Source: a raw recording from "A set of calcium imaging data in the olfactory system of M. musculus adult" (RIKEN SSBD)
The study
In vivo two-photon GCaMP imaging of the adult mouse olfactory system at several stages, from sensory neurons to mitral/tufted cells, comparing activity during nasal airflow and during odors at several dilutions.

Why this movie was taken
It is one of a series of repeated trials at different airflow rates (50, 100, 200 and 300 among those listed, probably mL/min). This is rate 300, field anterior2, trial 2. GCaMP (variant not recorded) reports calcium in olfactory sensory neuron axon terminals in olfactory bulb glomeruli. Both panels show the same 509 x 509 µm field, 1.99 µm per pixel. Left: fluorescence, fixed contrast. Right: dF/F against the mean of 0-9 s; black no change, red +12%, yellow +32%, white +60% or more, blue -10%, cyan -20%. There are 104 frames, 0.429 s apart, covering 0.0 to 44.2 s of a 45 s recording. Stimulus times are not recorded; airflow onset near 13 s is only inferred from sampled trials of the series, and its end is not given. Frames are a 3-frame running mean, without motion or bleaching correction. The scan is too slow to resolve single sniffs; fast flicker or banding may be aliasing.

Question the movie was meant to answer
Does calcium in sensory axon terminals change during nasal airflow at this rate, and if so where, when and for how long?

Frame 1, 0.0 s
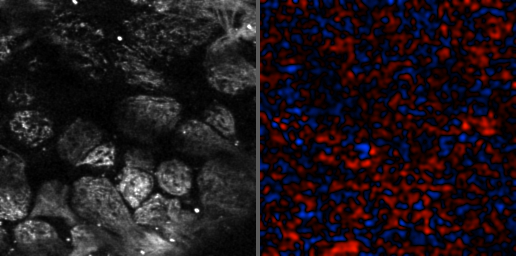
The tissue is the surface of the olfactory bulb, where axons of nasal sensory neurons end in glomeruli. Each glomerulus collects axons from neurons expressing the same odorant receptor, and their terminals release glutamate onto mitral and tufted cells. Spikes arriving there open presynaptic calcium channels, so GCaMP reports the input to the bulb, after any presynaptic inhibition by local interneurons. Here the labelled axons fill rounded glomeruli, roughly 60 to 125 µm across, with a fibrous weave. Dark gaps between them probably hold unlabelled juxtaglomerular cells, and the strands converging on one glomerulus are probably incoming nerve fascicles. Uneven resting brightness may reflect expression, depth or resting calcium, so it does not by itself rank activity.

The experiment asks whether moving air drives these terminals. In other work, many sensory neurons respond to pressure as well as odorants, apparently through the same cAMP cascade; airflow could also carry trace odor or alter sampling.

For now the terminals appear to be at baseline. dF/F is a fine mottle of small rises and falls that mostly ignores glomerular borders, as expected from noise. A slightly raised patch at one edge, over a glomerulus or nerve bundle, could be spontaneous input or slight tissue movement; one frame cannot separate them.

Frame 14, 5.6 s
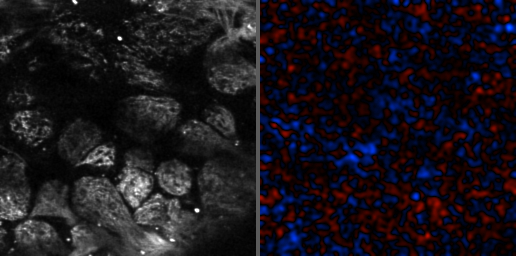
The sensory axon terminals are still at rest, and no glomerulus shows a lasting calcium rise. This is expected if the air has not yet started. The raised patch at the field edge had gone by 0.9 s, so it was at most a brief fluctuation, not the start of sustained input.

The clearest departure is a dip over the small, bright, coarsely woven glomerulus, faint at 3.9 s and still present at 5.6 s. It reaches about 10% in places but only 3-4% averaged over the glomerulus. A similar dip covered part of the reticular glomerulus near the lateral field edge at 2.6 s, about 3% on average, then faded. Because each dip stays largely within one glomerulus, it could be a lull in spontaneous firing of the neurons that share that receptor. Adjacent rises and falls along the small glomerulus's edge at the start suggest slight tissue movement, but this shifts the weave by well under 1 µm, enough to pattern an edge and too little to lower a whole glomerulus.

The whole field also ran slightly high in the first second, probably early bleaching or settling. Resting fluctuations are therefore within about 5% for a whole glomerulus, and an airflow response should exceed them or outlast them.

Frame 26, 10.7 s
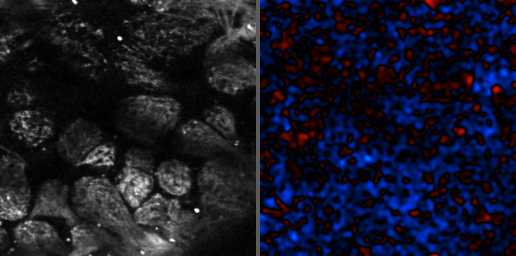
The terminals still show only local, short-lived fluctuations, before the inferred airflow onset. The small, coarsely woven glomerulus swings from its dip to a rise between 7.3 and 9.0 s, above 10% in its brightest strands but about 4% averaged over the glomerulus. By 9.9 s the rise is confined to one side, beside a dip, and by 10.7 s it has gone. The reticular glomerulus near the field edge rises from about 8.2 s, is strongest around 9.0-9.9 s, again near 4% overall, and has mostly faded by 10.7 s.

Brief spontaneous firing in two receptor-specific axon populations could produce this, as could breathing-driven input aliased by the slow scan. The paired rise and dip at 9.9 s points to a little tissue movement in the high-contrast weave, but sideways shifts here are well under 1 µm, too small to raise a whole glomerulus. Their earlier dips may also partly reflect a baseline average that includes these rises.

At 10.7 s much of the field falls by about 1%, across both glomeruli and gaps and most clearly in the large glomerulus below the converging fascicles. Bleaching, a focus shift or blood-flow change is likelier than selective presynaptic inhibition.

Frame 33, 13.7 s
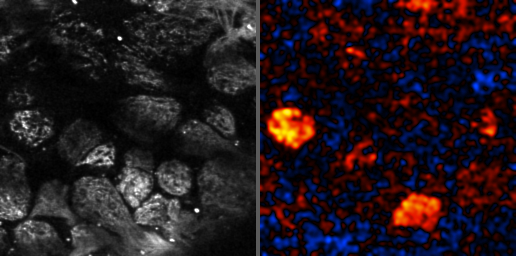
Two glomeruli now receive clear sensory input: the calcium rise begins faintly around 12.9-13.3 s and jumps by 13.7 s. The reticular glomerulus near the field edge averages about 20%, with brighter parts near 30%, and one beside the bright central cluster averages about 14%. Each rise fills its glomerulus and stops at the border with no paired dip, so this is presynaptic calcium entry, not tissue movement. Running-mean smoothing probably makes onset look earlier and more gradual.

The timing fits the inferred airflow onset. Because each glomerulus pools axons sharing one receptor, the airflow has probably recruited particular receptor populations, through pressure sensitivity or trace odor; this trial cannot say which. In other work, airflow drove sensory axons in about half of glomeruli, with strengths that differed between them (PMC13116878). Adjacent bright glomeruli stay near baseline, so resting brightness does not predict response.

Weaker, partial rises in the coarsely woven glomerulus, a small one near the opposite edge and the fibrous axon region need to persist to count. The dip in the large glomerulus below the converging fascicles was already present at 10.7 s, so airflow did not start it.

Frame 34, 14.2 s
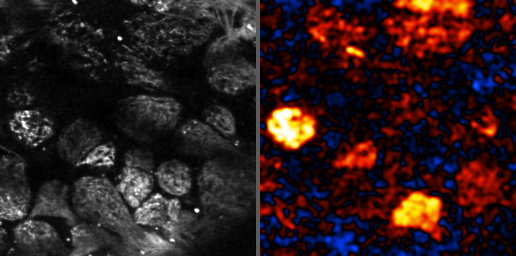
Airflow-linked input is now strengthening and spreading to more sensory axon populations. The reticular glomerulus doubles to about 43% on average, near 60% in its brightest parts, and the one beside the central cluster to about 27%. Sustained spiking probably lets presynaptic calcium accumulate faster than it is cleared, although slow GCaMP kinetics and the running mean also stretch the rise.

The coarsely woven glomerulus now rises over most of its area, to about 12%. With no paired dip and with growth across frames, this looks more like real input than its earlier swings. Two patches of the fibrous axon region also rise, by about 7-8%, with stronger rises near 25% at the field edge and in a short strand about 35 µm long, probably a small axon bundle. The large dim glomerulus near the opposite edge gains about 6%, still close to noise. These may be less sensitive or later-recruited populations, or simply weaker ones only now clearing the noise.

The small glomerulus near that edge has not grown beyond about 7%, and many bright neighbours stay near baseline, so recruitment remains selective.

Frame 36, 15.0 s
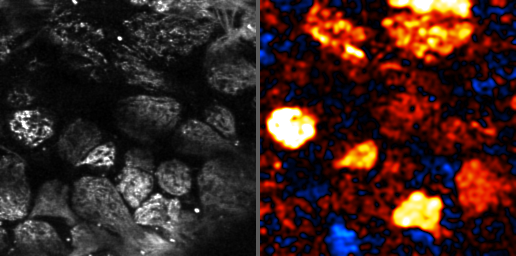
Sensory input is still building, and weaker axon populations now clear the noise. The reticular glomerulus exceeds the 60% display limit over much of its area, so its further growth cannot be read. The one beside the central cluster reaches about 43%. The coarsely woven glomerulus doubles to about 26%, confirming that its rise is real input. The large dim glomerulus fills at about 13%, and the big oval central one gains about 6%, still tentative. Similar onsets with different slopes suggest graded recruitment of receptor populations, although weak responses also cross the noise later.

The fibrous region climbs quickly, to about 16-20% on average in its two patches and to the display limit over much of the field edge and short strand. It lags the reticular glomerulus by nearly 1 s. The patches keep distinct borders, so they are probably glomeruli or like-receptor axons already sorted together, rather than mixed nerve fibres.

One glomerulus at the lower field edge dips by about 8-10%, deepening across frames. This could be presynaptic inhibition by juxtaglomerular GABA/dopamine cells or reduced tonic firing, but focus shift or blood-volume change remains possible.

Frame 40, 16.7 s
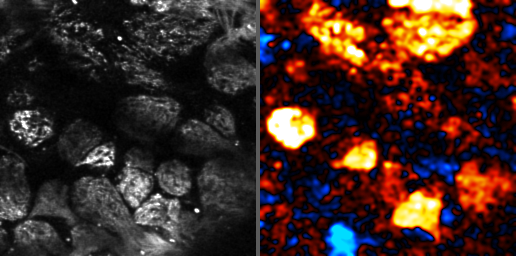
Sensory input is now sustained, and the axon populations follow different time courses. The glomerulus beside the central cluster has nearly levelled off just above 40%, as expected when calcium entry is balanced by clearance; adaptation or presynaptic inhibition could also hold it there. The coarsely woven glomerulus still climbs, to about 38%, as do the two fibrous patches, to 27-30%. The large dim glomerulus holds about 15%. The reticular glomerulus remains largely beyond the display limit.

The big oval glomerulus does not keep its rise: it peaks near 15.4 s at about 7% and breaks into scattered patches by 16.7 s, so its recruitment was at best brief. Its neighbour keeps a small, partial rise, and the bright glomerulus in the central cluster climbs to about 9%.

The lower-edge glomerulus keeps losing signal and much of it is at the display floor by 16.7 s, so its depth can no longer be read there. Its confinement while others rise favours reduced input over a general focus or blood-volume change. GABA-B inhibition of these terminals acts mostly within a glomerulus in other work (PMC7335155), and this one showed no input rise of its own, so reduced tonic firing is likelier. Dopamine from short-axon cells, which span glomeruli (PMC7304284), remains possible. A small axon patch at the same field edge as the reticular glomerulus also begins to dip, by about 9%.

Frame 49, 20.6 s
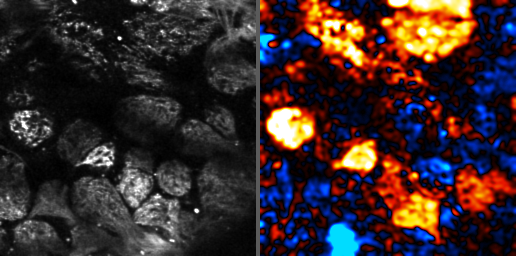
Airflow-linked input is sustained about 7 s after onset, but for most populations it has stopped building. The coarsely woven glomerulus holds at about 45%, while the one beside the central cluster eases from just above 40% to about 27% and the large dim one slips to about 12%. The two fibrous patches level off near 27-31%. The reticular glomerulus still sits largely beyond the display limit. The bright glomerulus in the central cluster peaks at about 14% near 18 s and keeps about 10%, so it probably does receive input.

Meanwhile, several non-responding glomeruli drift about 2-5% below baseline from roughly 18 s, including the one below the converging fascicles, while the big oval one has only returned to baseline. Such gradual, slight loss suggests bleaching, a focus change or altered blood volume. It is too small to explain the decline beside the central cluster, where adaptation or presynaptic inhibition is likelier.

The lower-edge glomerulus differs: it now lies almost wholly at the display floor, and its fluorescence continues to sink while its internal weave stays in view. Reduced tonic firing still fits this best. The small dipping patch near the reticular glomerulus also deepens, to about 13%.

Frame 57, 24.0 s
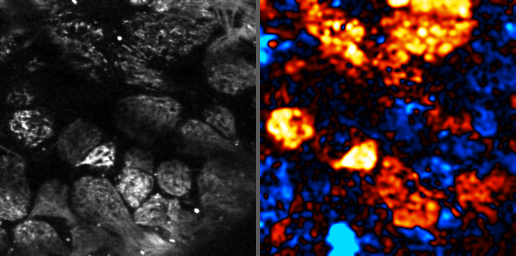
Input to several sensory axon populations is now waning, though not all together. The glomerulus beside the central cluster holds near 28% until roughly 22.3 s, then falls to about 14% by 24.0 s. The reticular glomerulus drops from near or beyond the display limit to about 35% over the same period, and the fibrous patches weaken from about 30% to 21-24%. Fewer spikes, or less calcium entry per spike, would let clearance outpace influx.

The coarsely woven glomerulus instead climbs to about 50% by 21.9 s and largely stays there. Non-responders dip slightly further by 24.0 s, but this is too small to explain the responders' losses, so bleaching or a field-wide focus change is not sufficient.

The similar timing of the declines could mean that airflow has ended or weakened, but the persistent glomerulus also allows receptor-specific adaptation or local presynaptic inhibition. The lower-edge glomerulus remains suppressed at the display floor, with no clear rebound yet.

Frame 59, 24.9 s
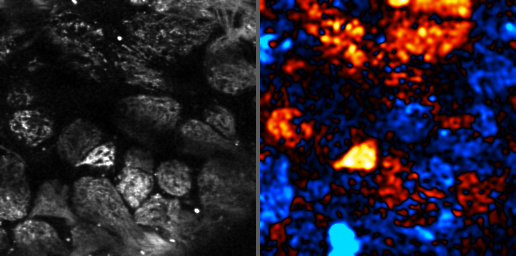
Input to the airflow-recruited axons is now shutting off quickly and nearly everywhere. In 0.9 s the reticular glomerulus falls from about 35% to 11%, leaving a partial rim, and the one beside the central cluster drops from about 14% to baseline. Losses this fast approach GCaMP's own decay, so spiking in these populations has probably nearly stopped and calcium is being pumped out. The fibrous patches and the field-edge axons also lose about 40-45% of their rise, somewhat less steeply, and the large dim glomerulus falls to about 3%.

Falls across several receptor populations now favour airflow ending or weakening around 23-24 s over separate adaptation in each, though the end time is not recorded. The coarsely woven glomerulus, still about 40%, is the exception: lingering trace odor, persistent cAMP signalling or slow calcium clearance could sustain it.

The lower-edge glomerulus stays at the display floor. If airflow has ended, its suppression outlasts the stimulus so far. Non-responders change little, arguing against a focus shift.

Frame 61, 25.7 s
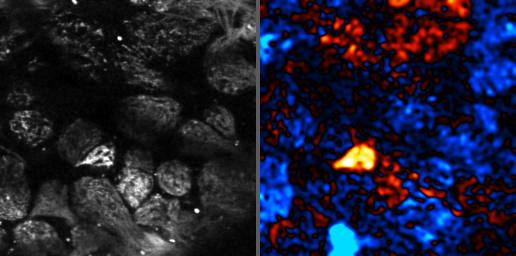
Input has now ended, or nearly so, in most airflow-recruited axon populations, and their terminals are clearing the remaining calcium. The reticular glomerulus breaks into weak fragments by 25.3 s and is at baseline by 25.7 s, without a clear undershoot. The one beside the central cluster does not stop at baseline: it falls about 6% below it, so its axons may be firing less than at rest. The two fibrous patches fall together, from about 12% to 4%, the field-edge axons from about 20% to 7%, and the large dim glomerulus reaches baseline. Nearly all responders share this shutdown, strengthening the case that airflow ended or weakened; the staggered timing could reflect differences in spiking, calcium extrusion or peak response.

The coarsely woven glomerulus barely eases, staying near 40%. GCaMP decay alone is unlikely to explain this when its neighbours cleared within a second or two, so its axons probably still fire. The bright central-cluster glomerulus also keeps a weak rise of about 5%.

The lower-edge glomerulus stays at the display floor, although its fluorescence is just starting to lift within that limit. Non-responders remain slightly low, without a matching fall.

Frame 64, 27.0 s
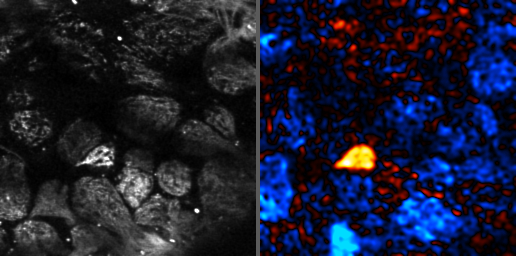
The terminals that had still been falling are now back to rest, completing the shutdown in all but one axon population. The two fibrous patches sink to scattered specks within the noise, and the field-edge axons fade with them, as expected when calcium extrusion finishes after spiking stops. The weak rise in the bright central-cluster glomerulus also thins to about 2%.

The coarsely woven glomerulus eases only from about 39% to 34%. Continued firing of this one receptor population remains the best explanation, though at a lower rate than during airflow.

The lower-edge glomerulus begins to lift visibly off the display floor: its deepest area shrinks and breaks up from 26.6 s, probably the first recovery of tonic firing or release from presynaptic inhibition.

The responder beside the central cluster deepens its undershoot to about 10% below baseline across most of its area. Reduced firing after a period of strong drive is likely. Thin rises along its border show slight tissue movement, but shifts well under 1 µm cannot lower the whole glomerulus this much.

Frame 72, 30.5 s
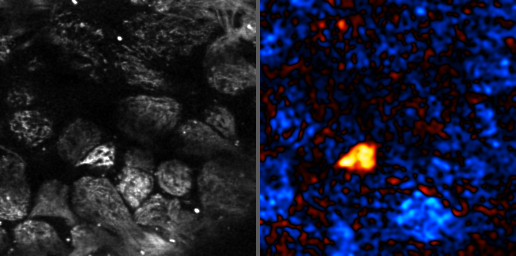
The axons of the lower-edge glomerulus are now being released from their suppression. Its deepest part is still at the display floor at 27.5 s, the whole lifts to about -12% by 28.3 s, and it is only patchily low, about -8%, by 30.5 s. About half of the true loss is regained near 28 s, some 4 s after the responders' half-shutdown, but the climb began by about 25.7 s beneath the display floor. The recovery is therefore slow rather than long delayed. A reversible dip that follows the excitatory responses points to an airflow-linked process rather than bleaching. Gradually returning tonic firing or fading presynaptic inhibition could explain it, though calcium alone cannot separate them.

The coarsely woven glomerulus falls further, to about 28% near 28-30 s, then turns upward to 32% by 30.5 s. Simple clearance would not turn upward, so this receptor population probably still fires more than 5 s after the others stopped. The last weak rises elsewhere have gone by about 28.8 s, apart from one small spot among the fibrous axons.

The responder beside the central cluster stays about 10-12% below baseline. The big oval glomerulus drifts back to near baseline by 30.0 s, so bleaching alone does not explain its earlier loss; focus, blood flow or reduced input could.

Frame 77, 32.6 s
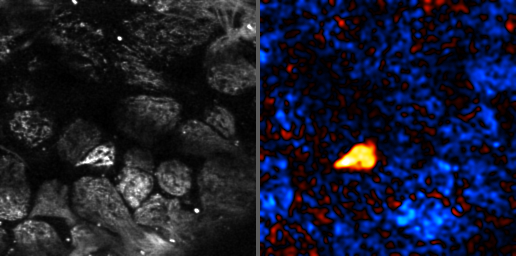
The one axon population still receiving strong input has fired up again, while the terminals that had dipped move back toward rest. The coarsely woven glomerulus climbs from under 30% to about 43% by 31.3 s, its narrow end rising with the rest, then eases to about 36% by 32.6 s. Calcium cannot climb again by clearance alone, so renewed entry must be outpacing extrusion about 7 s after most responders shut off. A fresh burst of firing in this receptor population fits best; sideways tissue shifts here are too small to raise the whole glomerulus, though an axial shift is not excluded.

The responder beside the central cluster eases slightly to about 9% below baseline, and the lower-edge glomerulus, near -4%, now lies close to the noise. Returning tonic firing or fading presynaptic inhibition could explain both. The persistent spot among the fibrous axons has faded by 32.6 s.

The glomerulus below the converging fascicles and several neighbours stay about 5% low, without a shared recovery, so bleaching or a focus change may still contribute there.

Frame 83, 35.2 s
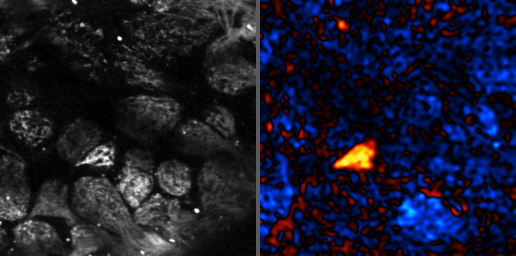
The coarsely woven glomerulus still receives input, but its second rise has subsided, about 11 s after most other airflow-recruited populations shut off. Its calcium falls from about 36% to 27%, returning to the level held before that rise, and the responding area narrows along one side. Calcium extrusion now slightly outpaces entry, probably because these axons fire less often. The decline is far slower than its neighbours' shutdown, so firing is probably tapering rather than stopping.

The responder beside the central cluster stays about 8-9% below baseline with little change since 32.6 s, so any recovery is slow. A thin rise along its border persists, showing slight tissue drift beside reduced firing or inhibition. Its round neighbour, by contrast, eases toward baseline.

One spot about 20 µm wide among the fibrous axons rises again, so it had not faded for good. A few axons may be firing, but movement of bright strands could look the same.

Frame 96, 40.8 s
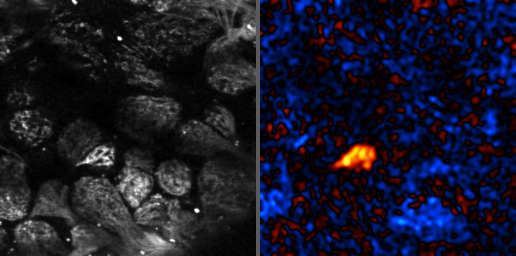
The coarsely woven glomerulus still receives input, but this is tapering slowly, about 16 s after most other populations shut off. Its calcium rise averages about 25% until roughly 37.8 s, then eases to about 21% by 40.8 s over a slightly smaller area. So slow a loss still fits axons that fire less often, with extrusion barely outpacing entry, better than simple clearance. The notch along its lower edge comes and goes, so movement probably shapes that border.

One small glomerulus near the opposite edge gains about 12-15% on one side by 39.1-39.9 s while its opposite side stays low, and the gain has mostly faded by 40.8 s. This looks like displaced axon weave rather than new input.

The glomerulus that had responded beside the central cluster recovers gradually, from about 8% to 6% below baseline, even as the rise along its border breaks up. Slowly returning tonic firing fits this better than drift or bleaching. The fibrous-axon spot weakens towards noise.

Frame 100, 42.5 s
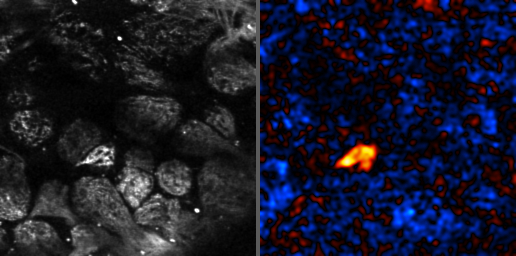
The coarsely woven glomerulus still receives input, and its decline has paused about 18 s after most other populations shut off. Its calcium rise dips to about 18% at 41.6 s and is back to 22% at 42.5 s, with the brighter part filling in slightly, so entry again matches extrusion. Passive clearance should have kept falling, which makes continued firing of this receptor population more likely. The notch on its lower edge deepens and then partly fills, so small tissue movements probably still shape that border.

The axons in the responder beside the central cluster continue their slow return, now about 5% below baseline, and the shallower dip in its round neighbour fades into the noise. Returning tonic firing, waning inhibition or a small focus shift could explain both. The gradual change in the former responder over more than 10 s fits a slow recovery better than a single shift.

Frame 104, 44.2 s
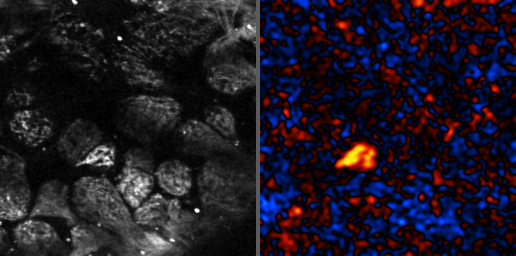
One receptor population is still receiving input as the recording ends, about 20 s after most others shut off. The coarsely woven glomerulus averages about 22%, roughly half its level during airflow, and its notch largely fills by 44.2 s, so calcium entry still matches extrusion. Its full duration remains unknown. Lingering odor, persistent cAMP signalling or raised spontaneous firing could sustain it, and a lasting focus shift could add to its size.

Elsewhere the terminals are at rest, without a second wave of recruitment. Thin rises along glomerular borders look more like tissue drift than input. The undershoot in the responder beside the central cluster has almost gone, at about 3%, and most non-responders are back within 1-3% of baseline, so little of their earlier loss was permanent bleaching.

In this trial, input was selective and began near the inferred airflow onset. Most responses lasted about 10 s from half-rise to half-fall, but one outlasted the recording.

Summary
Each olfactory bulb glomerulus pools axons from nasal sensory neurons sharing one odorant receptor, and their spikes admit presynaptic calcium, which GCaMP reports. Until about 12.9 s the terminals showed only brief fluctuations, within about 5% for a whole glomerulus. Input then rose selectively. The reticular glomerulus led, averaging about 43% by 14.2 s and passing the 60% display limit over much of its area by 15.0 s. The responder beside the central cluster reached about 43%, while fibrous axon patches (about 30%), the large dim glomerulus (about 15%) and the coarsely woven one climbed more slowly or more weakly. Several bright neighbours stayed within about 5%.

Input was sustained to about 22-23 s and had largely ended by 25.7 s, with fibrous axons clearing by about 27 s. The coarsely woven glomerulus peaked near 50%, fell to 28% by 28.8 s, rose again to 43% at 31.3 s and was still at about 22% when recording ended. One lower-edge glomerulus instead lost signal from about 14-15 s and passed the display floor of -20%. It began to recover by about 25.7 s, was halfway back near 28 s and close to baseline by 32 s. A small axon patch at another field edge dipped by about 15%.

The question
Yes: calcium in sensory axon terminals rises in particular glomeruli and fibrous axon patches, and falls in one glomerulus and one small patch. The movie answers where and when clearly. Onset at 12.9-13.7 s, the established pattern at 14.2-16.7 s and the shutdown at 23-27 s show most responses lasting about 10 s. Frames from 24.9 to 44.2 s show the persistent exception, whose end was not recorded.

The airflow link is indirect but strong. No stimulus times are recorded, yet three other trials at this rate recruit the same glomeruli at the same time (reticular half-rise 13.8-14.0 s) and shut down together near 24-25 s. This favours a stimulus lasting roughly 10 s. Response size varied severalfold between those trials in the fibrous and dim glomeruli, and in one trial at rate 50 the reticular response was mostly gone within about 4 s. In other work airflow drives sensory axons in about half of glomeruli (PMC13116878). The movie cannot separate pressure from trace odor or altered sampling. Single-sniff timing is unresolved, and the largest changes are clipped. Sideways tissue movement stayed below 1 µm, too little to produce the responses, and non-responders' slight losses largely reversed, so permanent bleaching is minor.

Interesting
1. The coarsely woven glomerulus stayed raised about 20 s after the others shut off and rose again near 31 s. Lingering odor, persistent cAMP signalling or spontaneous firing could sustain it. Persistence is clear and recurs in the other trials at this rate, though weaker in one; sustained firing is probable, because neighbours cleared quickly and clearance cannot climb again. Longer recordings, humidified odor-free air and an axial-motion control would test this.

2. The lower-edge glomerulus was suppressed during airflow and recovered slowly afterwards. The dip recurs in every other trial examined, including rates 50 and 200, so it is stimulus-linked rather than a chance focus shift. Reduced tonic firing is my preferred reading, perhaps through receptor-level inhibition by trace odor; GABA-B inhibition acts mostly within a glomerulus (PMC7335155), and here there was no local input rise to trigger it. Dopamine from short-axon cells remains possible. GABA-B and D2 receptor blockers, a calcium-insensitive marker and imaging of cell bodies in the nose could separate these.

3. The responder beside the central cluster undershot baseline by 10-12% from about 27 s and returned to about -3% by the end. The same undershoot follows airflow in the other trials at rates 200 and 300, and is deepest where the response was weakest, so drift or bleaching is unlikely. Post-stimulus reduction in tonic firing, or inhibition that outlasts excitation, is possible; calcium alone cannot tell. Varied airflow durations would show what sets its depth.

